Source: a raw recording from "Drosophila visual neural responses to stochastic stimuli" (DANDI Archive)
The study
The authors image neurons of the motion-detection circuit in the optic lobe of living Drosophila viewing visual stimuli. They alter ion channel expression in single cell types to ask how input timing relates to the speed tuning of the direction-selective T4 (light-edge) and T5 (dark-edge) cells. T4 receives excitation from Mi1 and Tm3 and inhibition from Mi4 and the amacrine cell CT1.

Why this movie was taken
It is one of many recordings across manipulated and control flies, not chosen for what it shows. This female carries RNAi against the calcium channel cacophony in CT1; the imaged T4 and T5 neurons express GCaMP6f (brighter when calcium rises). Two-photon, 930 nm. Left: fluorescence, fixed contrast. Right: dF/F against each pixel's 25th percentile in this clip, dim pixels damped, about -50% (black) to +582% (white). The clip covers 0-59.69 s of a longer session: 195 frames, about 0.31 s apart, each averaging 4 raw frames, assuming 13 Hz (the series header says 3 Hz). Stimulus identity and times, and scale, are not stored. Frames appear already motion-corrected, so black margins and jumps can occur; horizontal stripes or uniform flicker are probably stray stimulus light. Orientation may be rotated or mirrored.

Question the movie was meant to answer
Does T4/T5 calcium change during the session in this genotype, and if so when and where?

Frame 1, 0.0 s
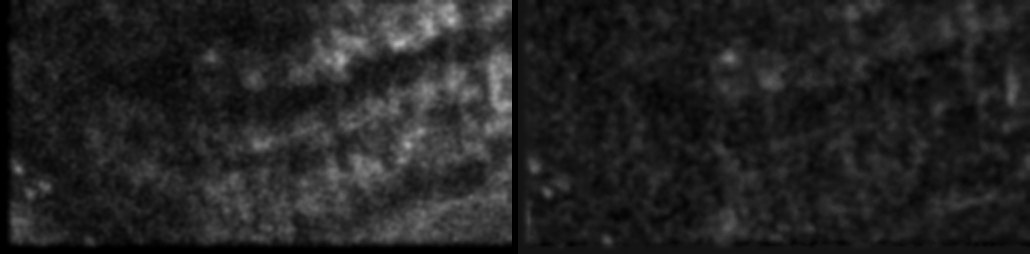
T4 and T5 cells are at or near their resting calcium level as the clip opens: GCaMP6f outlines their processes as oblique, patchy bands separated by darker gaps, while dF/F is low almost everywhere. The bands are probably layers of T4/T5 neurites. From other work, T4 dendrites lie in medulla layer 10, T5 dendrites in the first lobula layer, and both send axons to four lobula plate layers, each tuned to one direction of motion. I cannot assign each band from this frame alone. The clumps within them probably reflect bundled dendrites or axon terminals rather than single cells.

Each T4 cell compares inputs from neighbouring points in space: Mi1 and Tm3 excite it, while Mi4 and CT1 inhibit it. Motion in the preferred direction raises calcium; inhibition helps suppress the opposite direction. CT1 also contacts T5 and works as many nearly independent local compartments. Cacophony is the presynaptic channel whose calcium entry triggers release, so its knockdown should weaken or retime CT1's inhibition, perhaps altering speed tuning.

A few small spots beside the upper band and at the tissue edges sit modestly above baseline, which could be weak local activity, noise or slight movement. No layer-wide response is evident yet.

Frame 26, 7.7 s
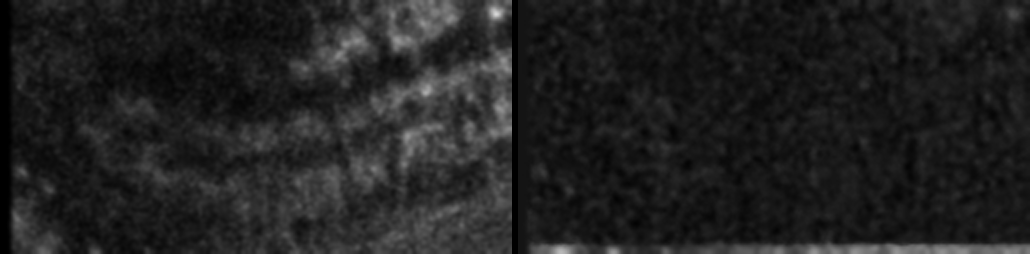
T4 and T5 stay near resting calcium throughout this interval: no layer brightens as a whole, and dF/F remains low across the neurite bands. The small spots beside the upper band have faded by 1.2 s. That is quick enough for a brief local GCaMP6f transient, but slight tissue movement would look the same, so I would not call it a response.

By 7.7 s the bands look thinner and their gaps darker, and some clumps have changed shape without a matching dF/F rise. The brain has probably shifted slightly, bringing a neighbouring slice of the same neurites into focus; the strip along the lower border fits such a shift and is not calcium.

T4/T5 usually need motion in their preferred direction to fire strongly, so this quiet may mean no effective stimulus was shown. It also suggests that weakening CT1 release, if the knockdown worked, does not by itself keep these cells strongly active.

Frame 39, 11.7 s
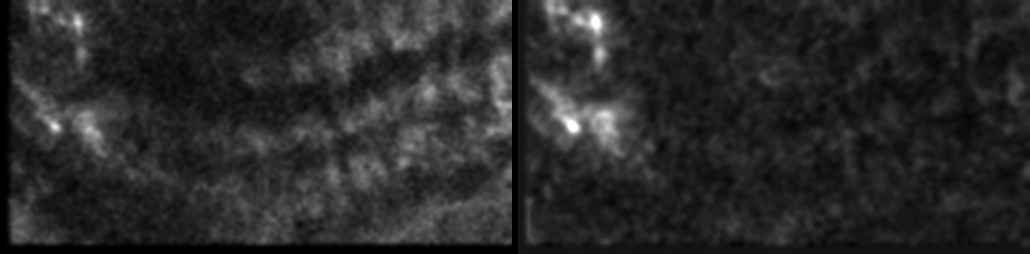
A few T4/T5 neurites at one end of the layers now take up calcium strongly, the first strong response in the clip. An oblique process there brightens faintly at 11.1 s. By 11.7 s it, a neighbouring clump and a separate beaded process stand far above baseline in dF/F. A several-fold rise within about 0.6 s fits calcium entry during strong depolarisation. Movement is a weaker explanation, because the main bands keep their positions and stay near baseline.

T4/T5 neurites are arranged retinotopically, so the restricted response probably means that motion has reached only part of the visual field, such as an edge entering the cells' receptive fields. If so, neighbouring columns should respond next. The separate bright groups may lie in two layers serving the same part of the eye, or be parts of the same cells; I cannot trace a connection.

A small spot beside the upper band responds first, rising from 9.5 s to roughly three times its baseline at 10.2 and 10.8 s before fading. It lasts over a second while the bands hold still, so it is probably a real but weaker local calcium response. Neither event can yet be attributed to the CT1 knockdown.

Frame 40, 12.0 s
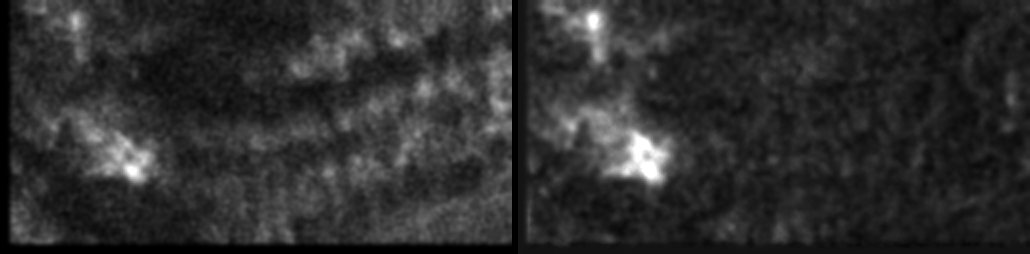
The calcium response is moving along the neurite layer: T4/T5 processes farther in from the edge of the field have now switched on, while those that responded first are already falling. The beaded spot that was brightest at 11.7 s has lost about 40% of its signal and the clump beside it has begun to weaken, yet a neighbouring clump that was near baseline rises to the top of the dF/F range within one frame. The main bands barely move, so tissue shift is unlikely to explain this.

This supports the earlier prediction that neighbouring columns would follow. Probably an edge is sweeping across the eye and exciting successive retinotopic columns in turn, each with a brief response; one step cannot prove a steady wave. The fast drop is plausible for GCaMP6f after a short input.

The separate beaded process stays bright in place, with only faint signal beside it, so it may belong to another layer with different timing. The rest of the bands remain near baseline, perhaps not yet reached.

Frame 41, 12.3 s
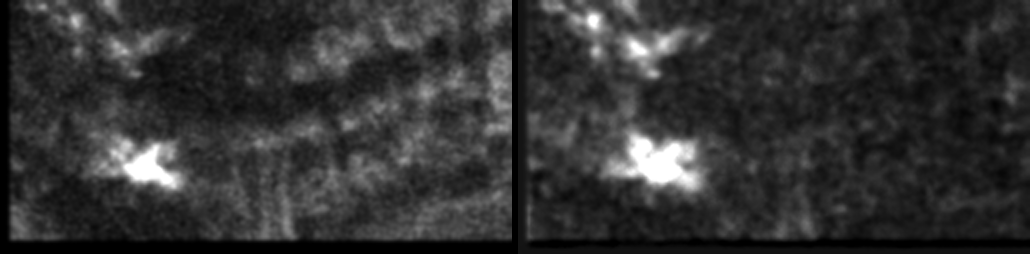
The calcium response has stepped farther inward in both active neurite groups, which strengthens the case for a travelling stimulus exciting T4/T5 columns in turn. In the lower group, the clump that switched on at 12.0 s stays at the top of the dF/F range and spreads inward, while the processes behind it fall back toward baseline. In the upper group, the beaded process dims and an oblique, branched process farther in rises from near baseline within one frame.

This corrects my suggestion that the upper group might follow different timing: it now advances the same way, roughly in step. Two layers mapping the same part of visual space would do this, as would dendrites and axon terminals of the same cells.

Thin parallel fibres below the main band, probably neurites running between layers, also look sharper, but their dF/F rise is small and the brain shifted slightly, so a focus change is likely. The remaining bands are still quiet.

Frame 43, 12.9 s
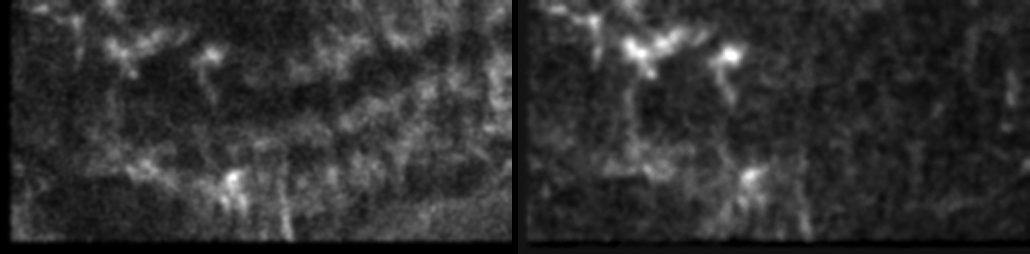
The T4/T5 response has advanced another step inward in both groups, and thin active neurites now run between the levels. The lower clump, still bright but dimming at 12.6 s, has fallen to about a third of its peak by 12.9 s, while a new, smaller clump switches on farther in. In the upper group, a knob with a descending stalk appears at a matching distance inward. These paired steps, with weakly active tissue between old and new sites, fit successive retinotopic columns being excited better than calcium spreading through the tissue.

A faint process runs between the oblique upper branch and the fading lower clump, and the new stalk points toward the new lower clump. These may be axons or cell-body fibres crossing the layers. In other work, T4 and T5 cell-body fibres pass through the lobula plate, and T4's make no synapses there [PMC6797552], so a bridge does not prove that both ends belong to one cell. If the bands are lobula plate layers, where each cell ends in a single layer, the paired sites are more likely different subtypes from nearby columns.

The oblique upper branch remains bright as its lower partner fades, so calcium may clear more slowly there, or other inputs may still be active.

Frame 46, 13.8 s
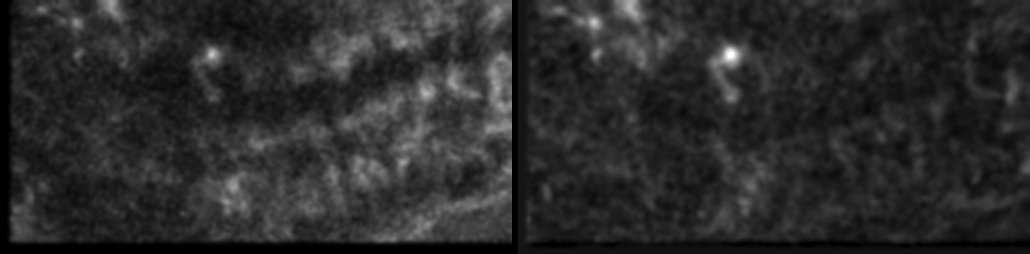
The travelling T4/T5 response stalls here: the last pair of active sites peaks and decays, and no column farther in switches on. The lower clump is still bright at 13.2 s, has lost about a third of its signal at 13.5 s and half at 13.8 s. The upper knob peaks at 13.2 s but, with its stalk, keeps most of its signal at 13.8 s. The edge may have stopped, left these cells' receptive fields, or reached columns whose responding cells lie outside this plane.

At 13.2 s a faint process almost bridges the stalk and lower clump, which fits a fibre crossing between layers but does not show that they are one cell. The oblique branch also outlasted its lower partner before fading, so slower calcium decay now looks like a repeated difference between levels, perhaps from different calcium channels, buffering or clearance. Continued input remains possible.

A patch at the upper tissue edge, behind the stalled front, was already above baseline during the sweep and strengthens at 13.5 s, just as the knob and clump decline. It could be a separate, later response; because it lies at the margin, slight movement may contribute.

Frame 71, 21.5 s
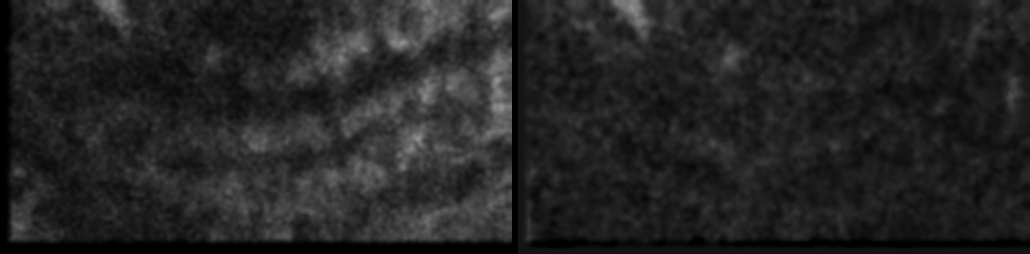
The same T4/T5 neurites now respond repeatedly, returning close to rest between bouts, so the earlier stall did not end their activity. The lower clump, oblique branch and knob are active again from 15.1 to 15.7 s and quiet at 16.3 s. The knob and clump are strongly active from 17.5 to 18.8 s and again from 20.0 to 20.6 s, then near baseline at 21.5 s. Repeated motion through the same receptive fields is the likely cause.

The patch at the upper tissue edge behaves in the opposite way. It is bright at 14.5–14.8, 16.0–16.6, 19.1–19.4 and 21.5 s, when the lower clump is weak, and dark while knob and clump are strongest. This alternation fits a second set of T4/T5 cells tuned to another direction or contrast. The brain also shifts slightly at several of these moments, so movement may exaggerate it.

From 19.1 to 19.7 s, neurites farther along the upper band and in the middle band also take up calcium, the first clear activity in the middle band. They rise together with the patch, so the same stimulus may drive both.

The lower clump and knob are often active together, but at 15.1 s the clump leads the knob. This weakens the idea that slower knob decay alone separates them; they may belong to different cells.

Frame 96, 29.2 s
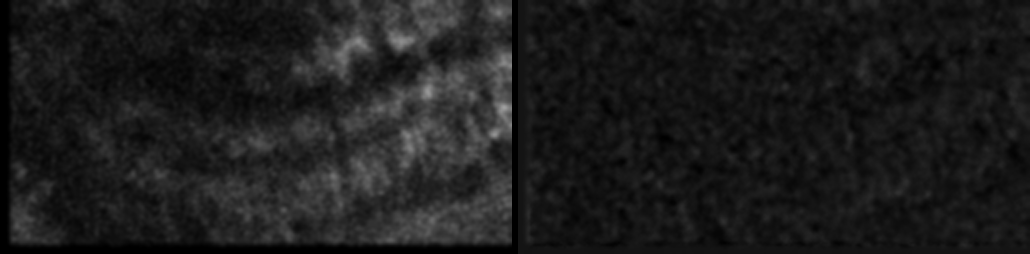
The T4/T5 neurites respond in one more local bout and then return to rest, ending about 15 s of repeated responses. At 22.8 s the knob, the lower clump and the oblique branched process rise together. By 24.0 s the clump has faded while the knob and its stalk remain active, and by 25.2 s the knob is quiet too. The knob outlasting the clump again fits slower calcium clearance there, although separate inputs remain possible.

Weaker signals follow. A thin curved process below the lower band is active from 24.0 to about 25.8 s, and a broad part of the lower band rises slightly at 24.9–25.8 s. A fibre crossing the bands at their far end switches on by 25.8 s and peaks near 26.5 s. It appears before the large brain shift at 26.2 s, so it is probably an active axon or cell-body fibre. The many parallel fibres that sharpen afterwards are probably movement into focus.

The upper-edge patch, bright until 22.5 s while the knob was quiet, goes dark after 23.7 s. It stays dark at 24.6–24.9 s although the brain is then displaced about as far as when the patch was bright, so it was probably a real calcium response. By 28.0–29.2 s the layers are quiet, suggesting that effective motion has stopped.

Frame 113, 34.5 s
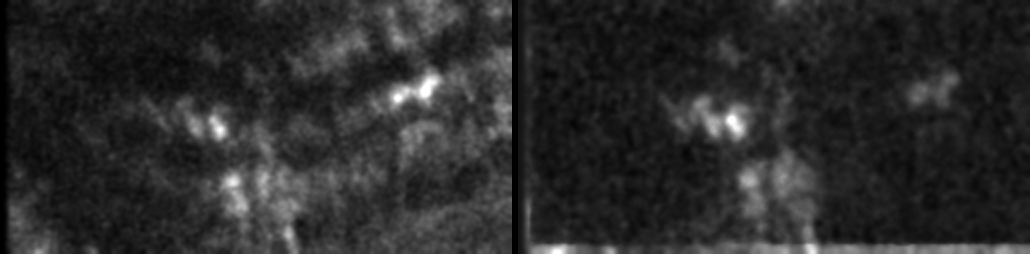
T4/T5 neurites stay at rest until 32.9 s, then a new bout begins, so effective motion had only paused. It starts in a different place: a two-lobed clump toward the far end of the middle band rises at 33.2 s and is near the top of the dF/F range at 33.5–33.8 s, with only a faint rise in the lower band. By 34.5 s that clump is fading, while a middle-level cluster and two lower clumps nearer the opposite end have risen sharply, one lower clump slightly ahead at 34.2 s. The bands largely hold their positions, so this is calcium entry rather than tissue shift.

An edge crossing the eye could excite the middle-level sites in turn, but no intermediate column is seen active, so separate stimuli or T4/T5 cells with different tuning are equally possible.

The middle and lower clusters are active together, and a thin process descends from the lower one, probably an axon or cell-body fibre. Two layers serving nearby parts of the eye would explain the shared timing, though no complete link is visible.

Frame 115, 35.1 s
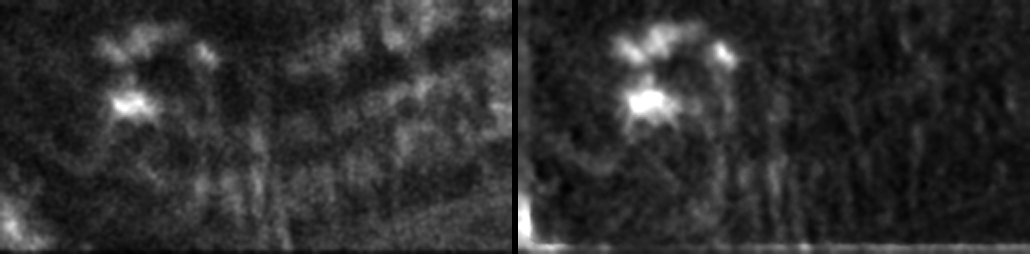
The T4/T5 response is now moving outward along the layers, opposite to the inward sweep seen near 12 s. The middle-level cluster active at 34.5 s gives way to an oblique branched process at 34.8 s, then to a clump farther out that reaches the top of the dF/F range by 35.1 s. Above it, a knob with a descending stalk switches on at 34.8 s, and a row of clumps farther out follows one step later. The lowest clumps and the far middle-band clump fade meanwhile.

An edge moving the other way across the eye could do this, probably exciting cells with the opposite preferred direction, although three frames cannot establish tuning. The near-12 s sweep ran mainly along the lower and upper levels, whereas this one is strongest at the middle level, as expected if layers hold cells tuned to different directions. The far clump lies at that middle level and may belong to the same sweep, but the gap between remains unseen.

Thin parallel fibres sharpen as the brain shifts, so their rise is partly focus; the clump's jump is too large and local for that.

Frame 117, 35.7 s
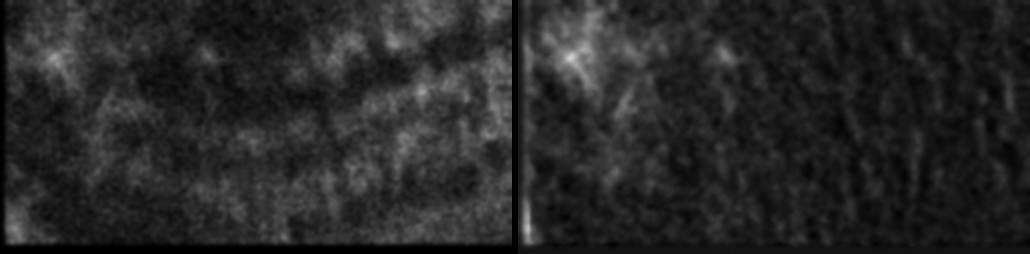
The outward sweep reaches the outer end of the T4/T5 layers and then dies away. At 35.4 s an oblique process joins the upper row one step farther out, while the clump that topped the dF/F range at 35.1 s has lost more than half its signal. By 35.7 s this process and most of the row have faded too, leaving a diffuse, branching patch of moderate calcium near the tissue edge, one step farther out again. An edge leaving these receptive fields, or moving on to columns outside the imaged field, would explain this.

The upper row and knob outlast the middle clump, another case of activity persisting longer in the upper level. The clump's fast drop is similar to that of the lower clump in the first sweep, so it is plausible for calcium after a brief input. The brain stays in nearly the same displaced position from 35.1 to 35.7 s, so movement explains neither the drop nor the edge patch well, although it may affect the thin fibres. A small rise in the lower band at 35.4 s is also brief. The rest of the layers stay near rest.

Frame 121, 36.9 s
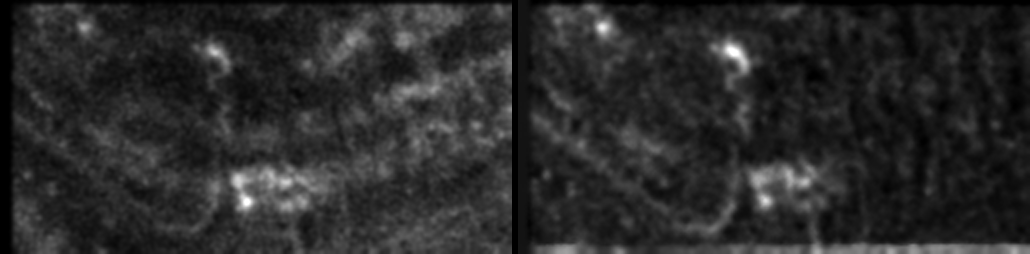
The T4/T5 neurites pause for about half a second, then respond again farther inward, so the outward sweep did not end the bout. The diffuse outer patch shrinks to a few spots by 36.0–36.3 s, and the layers are otherwise near rest. At 36.6 s a lower clump begins to rise, and by 36.9 s it and an upper knob with its stalk are strongly active. Probably a new motion stimulus has reached these receptive fields.

A thin, moderately active process now arrives from the outer edge, curves beneath the layers and turns up beside the clump toward the knob's stalk. It resembles an axon or cell-body fibre serving the knob. Because it passes the clump without clearly entering it, the knob and clump may be terminals of different cells in neighbouring columns, linked by shared timing rather than by one neurite.

The brain shifted around 36.6 s, so sharper focus probably helps reveal this fibre, but the clump's several-fold rise fits calcium entry better.

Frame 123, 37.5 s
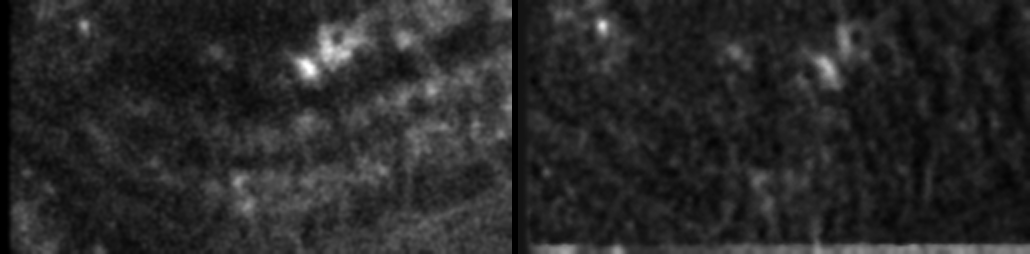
The T4/T5 bout moves to a new set of upper neurites as the knob and lower clump decline. The clump has lost about 40% of its signal by 37.2 s, when the knob has lost about 20%, and by 37.5 s both are down to roughly a third or a little more of their peak. At 37.5 s a spot and an adjoining ring-like cluster at the near end of the upper band light up within one frame. They were faintly visible beforehand and stay in place, so calcium entry is likelier than tissue shift. Their dF/F looks moderate partly because this band has a brighter baseline.

An edge moving inward could do this, but no comparable lower clump switches on below. The partner may be out of plane or delayed, or the upper site may belong to differently tuned cells that do not share the lower layer's input.

The curved fibre fades with the knob and clump, which fits a shared calcium decline, although a different looped fibre sharpens at 37.2 s, so a focus change probably contributes.

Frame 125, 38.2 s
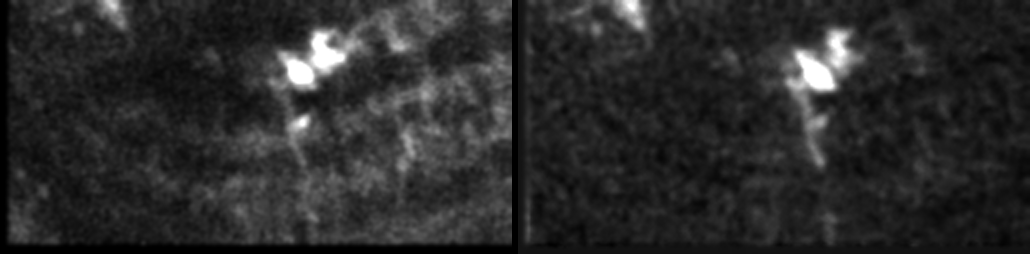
The T4/T5 neurites that lit up at 37.5 s were only at the start of their response. The spot and neighbouring ring-like cluster hold a moderate level through 37.8 s, then jump to the top of the dF/F range by 38.2 s. Activity does not step farther inward; the same site intensifies, probably because motion now drives these cells more strongly or more of them together.

A thin process now runs down from beside the spot toward the lower band, carrying a small swelling at the middle level that began to rise at 37.8 s. This is the clearest continuous link between levels so far, so the missing partner at 37.5 s may have been partly delayed. The process looks like an active axon or linking neurite, but no lower clump joins in.

A separate patch at the upper tissue edge also switches on at 38.2 s. The brain shifted slightly, so focus may sharpen the thin process, but not explain the large rise in the spot and cluster.

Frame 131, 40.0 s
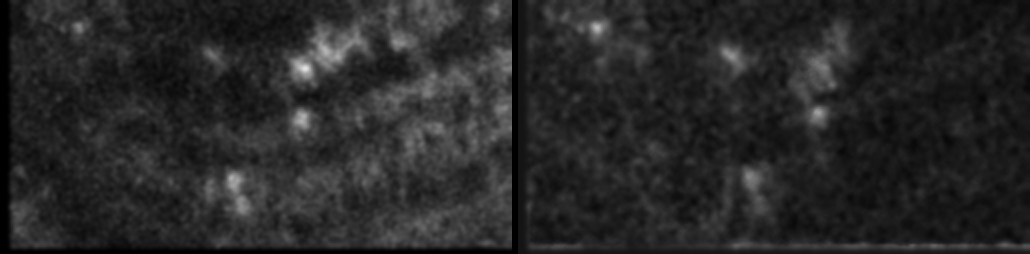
The strongly driven T4/T5 neurites now decline, and a weaker pair farther out switches on. The upper spot stays near the top of the dF/F range until 38.8 s, while the ring-like cluster has begun to fall; both drop steeply by 39.1 s and linger at a lower level. The mid-level swelling began to rise one frame after the spot, is brightest at 38.5 s and remains visible at 40.0 s after most of its thin process has faded. The spot is too bright on this display to time its peak, so only the later onset is secure. This fits one active neurite with unequal calcium entry or clearance along it.

At 39.1 s an upper knob and a lower clump farther out rise together, modestly, and persist to 40.0 s. They resemble the pair active at 36.9 s, so shared timing of the two levels regains some support. An edge moving back outward could do this, as could a weaker or less preferred stimulus; one step cannot decide.

From 39.1 s the spot and swelling brighten in alternate frames as the brain shifts, so those flickers are probably focus changes, not new responses.

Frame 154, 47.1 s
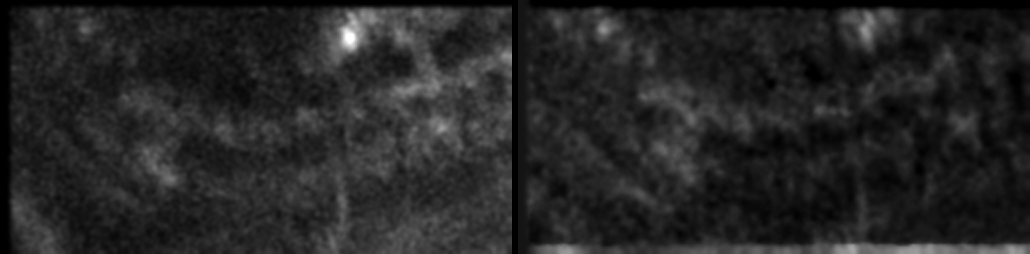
The T4/T5 neurites keep responding in short bouts, with two groups taking turns. The knob and lower clump peak together at 40.9 s; the clump is weak by 41.5 s, whereas the knob lasts until about 42 s. A process at the upper tissue edge is active from 41.8 to 43.1 s, then fades as the lower clump returns at 43.7 s and the knob joins at 44.0 s. This time the knob fades first, leaving the clump strong at 44.6 s, so neither site is always the slower and their pairing is loose. They probably belong to different cells. The edge process returns at 45.8–46.8 s, once both are quiet.

This repeated alternation would fit cells tuned to different directions or contrasts. The edge is sensitive to brain shifts, but comparable shifts during the quiet before 33 s left it dark, so movement alone is unlikely.

An upper-band spot farther in is bright at 40.9–41.2 s, again near 44.0–44.9 s and at 47.1 s, when a thin process lies below it, possibly its neurite. The brain is displaced in the same way each time, but a similar displacement near 37 s left the spot dim, so calcium probably rises too. The broad, weak dF/F rise along the bands at 47.1 s is probably mostly movement: the bands have changed shape and neighbouring gaps darken.

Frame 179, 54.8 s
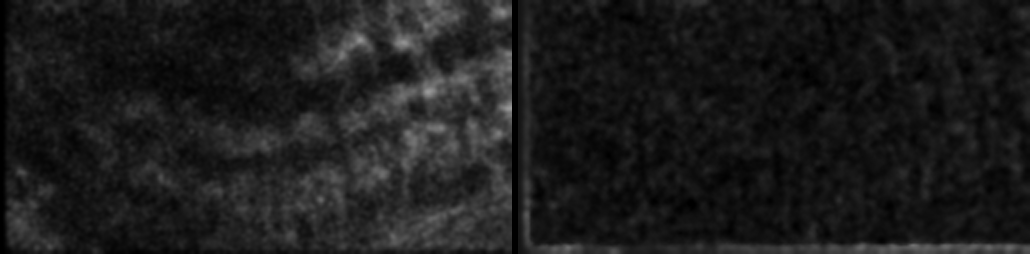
The T4/T5 neurites fall largely quiet after 47.1 s, broken by one strong local response. The upper-band spot and the thin process below it are gone by 48.3 s. Their shared loss fits one neurite returning to rest, but the brain also shifted. The broad, weak dF/F rise vanishes as the bands regain their usual shape, which supports movement as its cause.

Only a small spot in the middle band and a thin fibre near the outer end rise faintly at 49.5 s, too weakly to call responses. From 52.6 s a rounded spot farther inward along the upper band rises, adjoining looped processes follow, and both are brightest at 53.5 s. The brain moves during this time, but neighbouring bands show no comparable rise, so calcium entry is the likely cause. The response weakens by 54.2 s and is gone by 54.8 s.

No clear middle- or lower-band response joins in, so this could be one cell or a few, with their partner neurites out of plane. Probably a stimulus crossed a small receptive field that earlier bouts had rarely reached. The other neurites stay at rest, so the quiet seen earlier in the clip has returned.

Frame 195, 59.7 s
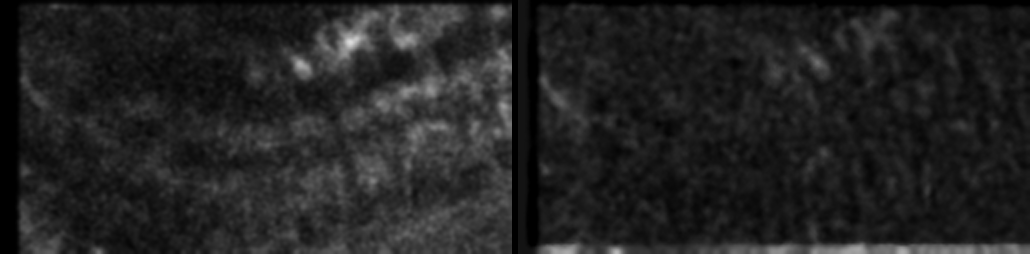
A small group of T4/T5 neurites gives one last, modest response before the clip ends. The layers rest until 57.2 s, when only thin fibres at the outer end sharpen as the brain shifts. By 58.2 s a spot at the near end of the upper band rises, with faint spots below it in the middle and lower bands. The upper spot's dF/F peaks at 58.5–58.8 s, with weak signal beside and below it, and is fading by 59.1 s. This vertical alignment fits neurites serving one retinotopic column, although brain shifts may contribute to the weaker spots. A small beaded process farther in also brightens at 58.8 s and is gone by 59.7 s. As the first spot fades, a second spot farther in along the upper band brightens at 59.1–59.4 s, then falls by half; this could be an inward step, though the brain shifts at the same time.

The response is weaker than the strongest earlier bouts, probably reflecting a less effective stimulus or partly out-of-focus cells. Across the clip, T4/T5 calcium rises strongly in brief local bouts from about 11 s, sometimes sweeping along the layers. Without stimulus times or a matched control for these cells, the movie cannot show what CT1 knockdown changes.

